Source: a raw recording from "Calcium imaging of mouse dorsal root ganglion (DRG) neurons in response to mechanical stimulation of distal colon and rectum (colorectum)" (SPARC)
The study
The authors removed mouse colorectum with spinal nerves and dorsal root ganglia (DRGs, T12 to S1) still attached, kept them in warm Krebs solution, and applied mechanical and chemical stimuli to the colorectum while imaging whole ganglia. The aim was to characterize colorectal afferents and where their cell bodies lie.

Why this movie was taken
It is one of many recordings collected to survey neurons across ganglia, animals and stimuli. It shows the S1 DRG of a male, 20 weeks old, zymosan group. VGLUT2 sensory neurons express GCaMP6f (brighter when calcium rises); only a small share of a ganglion's neurons serve the colon. The stimulus, read from the file name, is probably graded distension (15 to 60 mmHg); onset times are not recorded. 'Lyr2' is not explained. Top: widefield fluorescence, reduced in size. Bottom: same field, aligned, each spot's rise over baseline relative to its surroundings (black none, white 5%), lightly smoothed; it hides field-wide changes, and movement, focus shifts or debris can light it up. Rings or crescents are probably dust. 175 frames, 0 to about 35 s (estimated), about 0.2 s apart; one in 12 kept, so brief events may be missed. Scale unknown.

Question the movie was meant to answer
Does fluorescence change in any ganglion neurons during the recording and, if so, which, when and for how long?

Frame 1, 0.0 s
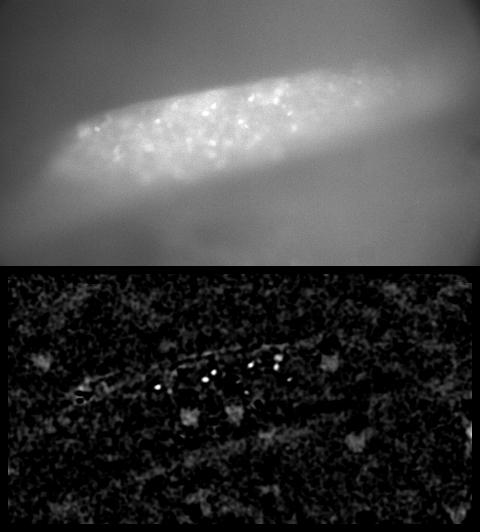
The S1 ganglion holds the cell bodies of sensory neurons, each with one axon that splits toward the periphery and the spinal cord. In mice, colorectal afferents at this level run mainly in the pelvic nerve. Stretching the gut wall opens mechanically gated channels in their endings; spikes travel to the ganglion and can invade the soma, where voltage-gated calcium channels open and GCaMP6f brightens. Calcium then falls as it is pumped out and buffered. The probable distension series tests which somata are recruited and for how long. Zymosan is used elsewhere to irritate the colon and sensitise afferents, but one recording cannot show that effect.

The VGLUT2 neurons pack the elongated ganglion, with bright somata standing out from a hazy glow of out-of-focus cells. Resting brightness mixes reporter level, depth and calcium, so it does not identify active cells. About six compact somata along the upper flank, plus a few weaker ones, already exceed their baselines. They may have entered the recording with raised calcium, from spontaneous firing or a stimulus already under way, but early bleaching or a focus offset could also do this. The broad patches and ganglion-edge lines are probably dust and movement. Whether these cells decay individually will help decide.

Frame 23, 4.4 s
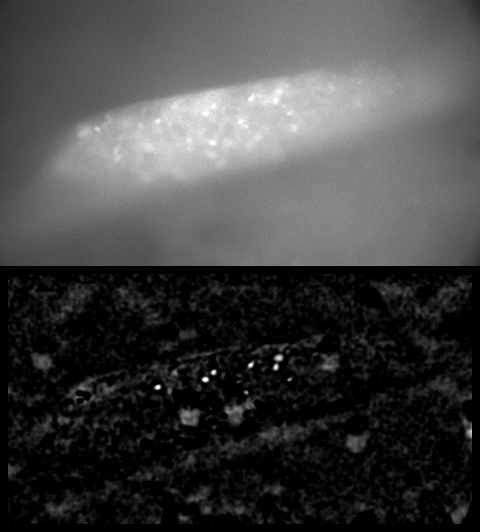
One mid-ganglion neuron, lying toward the lower flank, raises its calcium alone while the tissue is still. Its soma begins to brighten at about 2 s and is still climbing at 4.4 s, by roughly 2% of the local glow, and the brightening stays in one soma-sized place beside a dust patch. In mouse DRG somata in vivo, a single spike lifts GCaMP6s in about 0.2 s and its signal decays with a time constant near 0.7 s (PMC5898788). GCaMP6f should be at least as quick, so a climb lasting over 2 s suggests repeated spikes, with calcium entering through voltage-gated channels faster than pumps remove it. The same soma also brightens alone, for about 5 s, in a shear-flow recording of this ganglion, which argues against debris. What drives it is unknown: spontaneous firing is likely, but a colonic or other S1 input is possible.

The six or so upper-flank somata hold steady together to within a percent or two. That rules out the decay of a recent burst and any fast bleaching. In the shear-flow recording, after a small early shift, the same somata stay sharp and bright to the end, so this is probably their resting brightness in good focus and not raised calcium.

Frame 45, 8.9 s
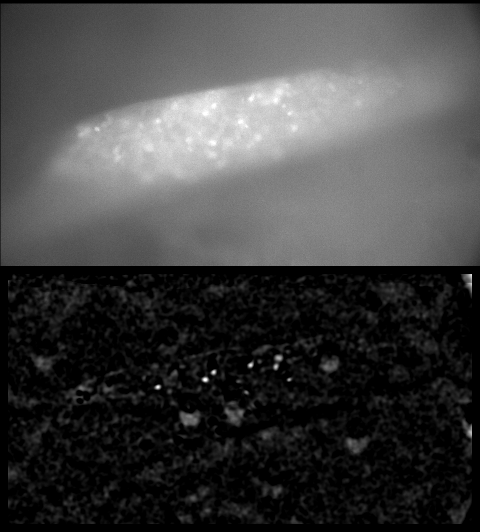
The mid-ganglion neuron stops gaining calcium: its soma peaks at about 4.8 s and returns close to baseline by about 8 s. That fall over roughly 3 s is slower than the decay after one spike, so it probably kept firing at a declining rate while pumps and buffers cleared the cytosol. No neighbour rises and falls with it.

The ganglion itself starts to move between about 4.4 and 5.2 s, shifting across its long axis and then creeping on. A first distension step pulling on the nerve could do this: in this group's published protocol, pressure steps of 15, 30, 45 and 60 mmHg last 5 s each (PMC6513768), and an L6 ganglion in the same dataset begins to move at nearly the same time. If so, the early neuron fired before the stretch and was not recruited by it.

The upper-flank somata lose about 6% of their contrast as the movement begins and only a little more by 8.9 s, while the lower-flank somata slowly become more distinct. Opposite drifts that begin with movement favour a small tilt in focus over adapting afferents or bleaching, which should not sharpen the other flank.

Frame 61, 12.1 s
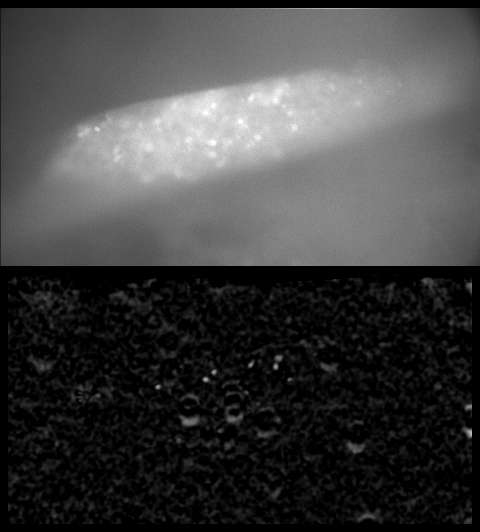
The ganglion makes a second, larger shift at about 11.1 to 11.5 s, and its two flanks change in opposite directions at that moment. The upper-flank neurons together fall from about 91 to 80% of their starting contrast, including the isolated soma toward the tapered end. Three or four lower-flank somata become more distinct over the same second and now rise above their own baselines. Fixed dust splits into crescents around the aligned tissue.

Calcium clearance after a drop in firing could dim one group, but it would not make another group brighten in the same fraction of a second across the ganglion. A tilt that takes one flank out of focus and brings the other in explains both, and other bright neurons mid-ganglion stay nearly as distinct, as expected near the axis of the tilt.

The shift comes about 6.3 s after the first movement, which fits the second of a series of 5 s distension steps with short gaps, though no pressure trace confirms it. Stretch of the gut pulling on the nerve is then the probable cause. Gut contraction is less likely if the bath held nifedipine, as in this group's published preparation (PMC6513768), because blocking L-type calcium channels quiets smooth muscle. No soma changes out of step with its flank.

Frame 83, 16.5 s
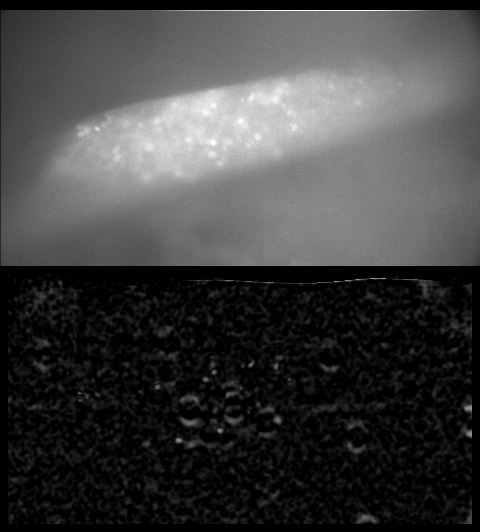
The two flanks keep drifting apart gradually from 12.1 to 16.5 s while the ganglion creeps slowly sideways. The upper-flank neurons sink from about 80 to 70% of their starting contrast. The lower-flank somata that appeared at the last shift go on strengthening, with no onset of their own.

The upper somata grow wider as their peaks fall: the best isolated ones have broadened by up to about a third since the start, with the total light from each changing much less. That is what defocus does. Calcium clearance should instead dim the whole soma without spreading it. The faint line along the upper ganglion edge disappears while one appears along the lower edge, again as if the tissue were rolling.

Higher-threshold afferents recruited by stretch could raise calcium in the lower-flank cells, but a spike burst usually lifts GCaMP6f in well under a second, and these cells climb together over seconds as the tissue creeps. None is yet a convincing responder. A rise in one soma, independent of its neighbours, would count for more.

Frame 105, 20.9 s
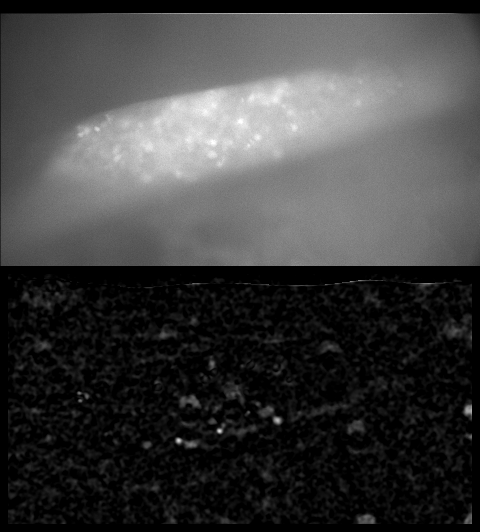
The ganglion shifts a third time between 17.3 and 17.9 s, about 6.4 s after the second shift, probably tilting further. The upper-flank somata drop together from about 72 to 59% of their starting contrast, which takes most of them to or below baseline, although they remain visible in the fluorescence itself. Three lower-flank somata brighten together in the same fraction of a second, then hold nearly steady to 20.9 s. The faint line along the lower ganglion edge also strengthens and realigns with the tissue.

Several upper-flank cells now leave small rings around dark centres, as expected when a soma blurs and its light spreads outward. Calcium clearance should instead dim the whole cell body, so a focus change is the better reading of the upper-flank signals.

The regular spacing of the three shifts fits a distension series that pulls on the nerve at each step. Such a step could also recruit higher-threshold afferents, so calcium entry in the lower-flank cells is not excluded. Yet their joint step and flat plateau, locked to movement and mirrored on the other flank, make sharper focus likelier. A change in one of them while the ganglion stays still would reopen the question.

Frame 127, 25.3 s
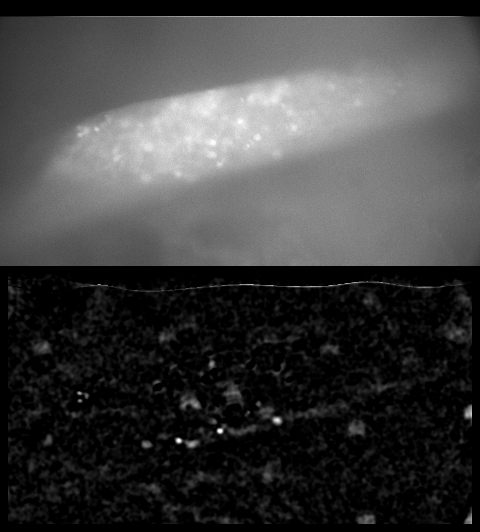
The ganglion makes a fourth, smaller shift at about 24.1 to 24.5 s, some 6.5 s after the third, and no neuron shows an independent calcium response between 20.9 and 25.3 s. Four evenly spaced shifts match the four pressure steps of this group's published distension protocol (PMC6513768), so this one is probably the highest pressure, although no pressure record confirms it.

The three brightest lower-flank somata hold steady until then and brighten slightly with the shift, along with dimmer neighbours on the same flank. The upper-flank somata fall again, to a little under half of their starting contrast, and the rings around their dark centres sharpen. The best isolated ones are now clearly wider than at the start while their total light has changed far less than their peaks, so that flank has blurred further as the lower one comes into better focus.

Sustained firing could keep calcium entry matched to extrusion in the lower-flank cells, and slowly adapting afferents do this under held stretch. But it would not explain why their small rise coincides with movement and with opposite changes across the ganglion. A few tiny spots at the tapered end also strengthen slightly and probably reflect sharper focus too.

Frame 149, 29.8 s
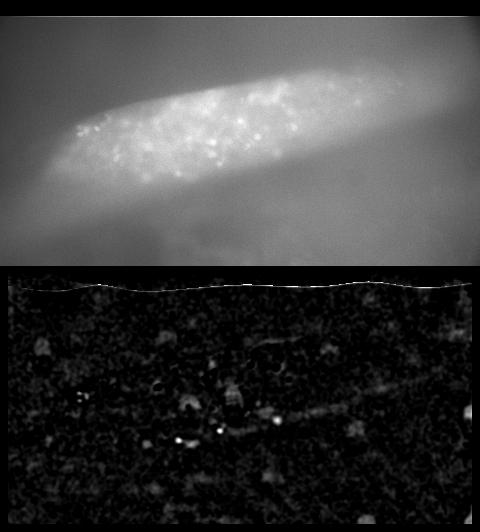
No neuron visibly starts or ends a calcium response between 25.3 and 29.8 s. The three brightest lower-flank somata and their dimmer neighbours keep nearly the same signal throughout, with only small flicker. The display ceiling could hide a slow fall in the brightest, but the dimmer neighbours are below it and do not fade either.

The ganglion moves little now, so this is a fairer test of calcium than the earlier shifts. Firing that varied or adapted should make individual somata rise or decay as entry and extrusion fell out of balance. Steady discharge in every one of these cells remains possible, but a new resting tilt explains the shared plateau more simply. The lower-edge line and the rings around dark-centred upper-flank cells persist alongside it, as a held focus change predicts. Any distension step here recruited no soma that this sampling catches, though a brief, weak transient could fall between the kept frames.

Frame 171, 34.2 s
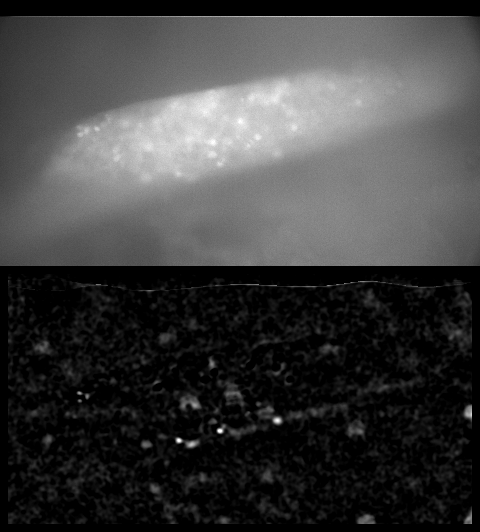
No neuron visibly starts or ends a calcium response between 29.8 and 34.2 s. The three brightest lower-flank somata and their dimmer neighbours hold their plateau, and the lower-edge line and dark-centred upper-flank cells persist. If the fourth shift near 24.3 s was a 5 s pressure step, the gut was probably released by about 30 s. Afferents driven by that stretch should then have fired less and let their calcium fall, yet the lower-flank signals do not drop. The ganglion does not spring back either, so it seems to have settled into a new tilt.

Over the whole recording, upper-flank somata lost contrast and lower-flank somata gained it in opposite steps at about 5, 11.3, 17.7 and 24.3 s, each with a movement of the ganglion. Focus therefore accounts for most of both. The exception is the mid-ganglion soma that rose alone from about 2 s, peaked near 4.8 s and recovered by about 8 s. It is the one convincing independent transient, and it began before the movements.

That does not show the colorectal afferents were silent: few S1 neurons serve the colon, the stimulus timing is inferred, and weak, brief or already sustained firing could be missed. A stable ganglion with marked pressure steps would be needed to decide.

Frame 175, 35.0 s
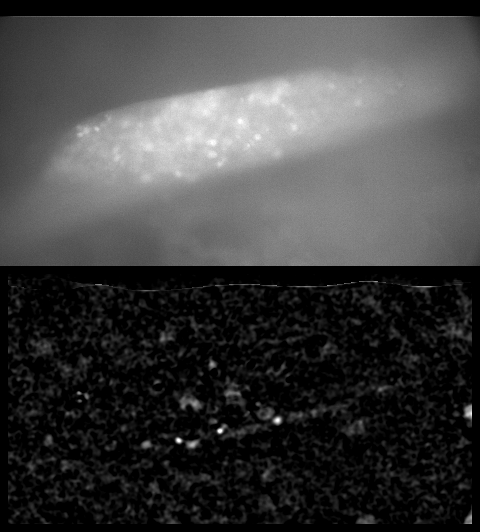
No neuron visibly starts or ends a calcium response in the last 0.8 s. The three brightest lower-flank somata, their dimmer neighbours and the tiny spots at the tapered end keep their signals to within flicker, and the ganglion barely moves. The last frame is grainier throughout, probably because smoothing has fewer frames to draw on at the end, so its weaker patches and lower-edge line are not evidence of calcium being cleared.

Less than a second of steadiness adds little: tonic firing could balance calcium entry against extrusion, and a held tilt would look the same. The lower-flank elevation therefore lasts to the end of the recording without a recovery that could be timed, and its link to the earlier movements still makes focus the likelier cause. The movie identifies one active neuron, the mid-ganglion soma that fired early, but no convincing responder to distension, and it cannot tell silent colorectal afferents from sustained, weak or very brief firing.

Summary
The S1 ganglion houses sensory neuron somata whose peripheral axons reach, among other targets, the colorectum. Stretch-evoked spikes that invade a soma open voltage-gated calcium channels and brighten GCaMP6f; extrusion and buffering then dim it. One mid-ganglion soma did this alone: it rose from about 2 s, peaked near 4.8 s at some 2 to 3% above the local glow, and was close to baseline by about 8 s. The slow climb suggests repeated spikes. It began while the tissue was still, and the same soma brightened alone in a shear-flow recording of this ganglion.

The larger changes were probably not calcium. The ganglion shifted at about 5, 11.3, 17.7 and 24.3 s without returning. With each shift, about six upper-flank somata lost contrast, ending at a little under half of their starting value, while three or four lower-flank somata gained it. Isolated upper somata grew wider with their total light changing far less than their peaks, and several became dark-centred rings. A tilt that blurred one flank and sharpened the other explains this. Sustained firing could keep calcium raised, but explains opposite, movement-locked steps less well. In the shear-flow recording, where the ganglion moved little, the upper-flank somata stayed sharp and bright to the end.

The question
Yes, for one neuron. A mid-ganglion soma toward the lower flank brightened from about 2 to 8 s, independently of its neighbours. It is probably a real calcium transient, but it started about 3 s before the first likely distension step and did not recur at later steps, so spontaneous firing or another S1 input is likelier than a distension response.

Fluorescence also changed in upper-flank somata (above baseline from 0 s, mostly gone by 17.9 s) and in lower-flank somata (above baseline from about 11.3 s to the end, with a slow gain from about 5 s). These changes are mainly focus. No soma was convincingly recruited by distension. In comparison, an L6 ganglion in the dataset held a soma that rose and fell with the first two movement steps. A negative result is unsurprising: in this group's earlier survey only 8.3% of 791 responsive colorectal afferents lay in S1 (PMC6513768). With one frame in 12 kept and no stimulus record, weak, brief or sustained responses remain possible.

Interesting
1. The early-firing soma was active in two recordings under different stimuli. It may fire spontaneously, perhaps after its axon was cut in dissection, or serve an organ other than the colon. I am confident of the transient, not of its cause. Recording it with no stimulus, then blocking the pelvic nerve with lidocaine, would test whether its spikes arise in the periphery.

2. The four shifts are about 6.4 s apart, close to the published series of 5 s steps at 15, 30, 45 and 60 mmHg (PMC6513768), and the L6 ganglion moves at nearly the same times. The movement may therefore be an unintended record of the stimulus. Unlike L6, this ganglion did not spring back after each step, perhaps because its nerve was slack or slipping. Recording pressure alongside nerve position, with the colorectum detached as a control, would test it.

3. Tiny spots at the tapered end, smaller than most somata, strengthened with the tilt. They could be small neurons, axon profiles or autofluorescent granules in neurons or macrophages. Confidence is low. Confocal stacks, reporter-negative controls, and neuronal and macrophage staining would identify them.

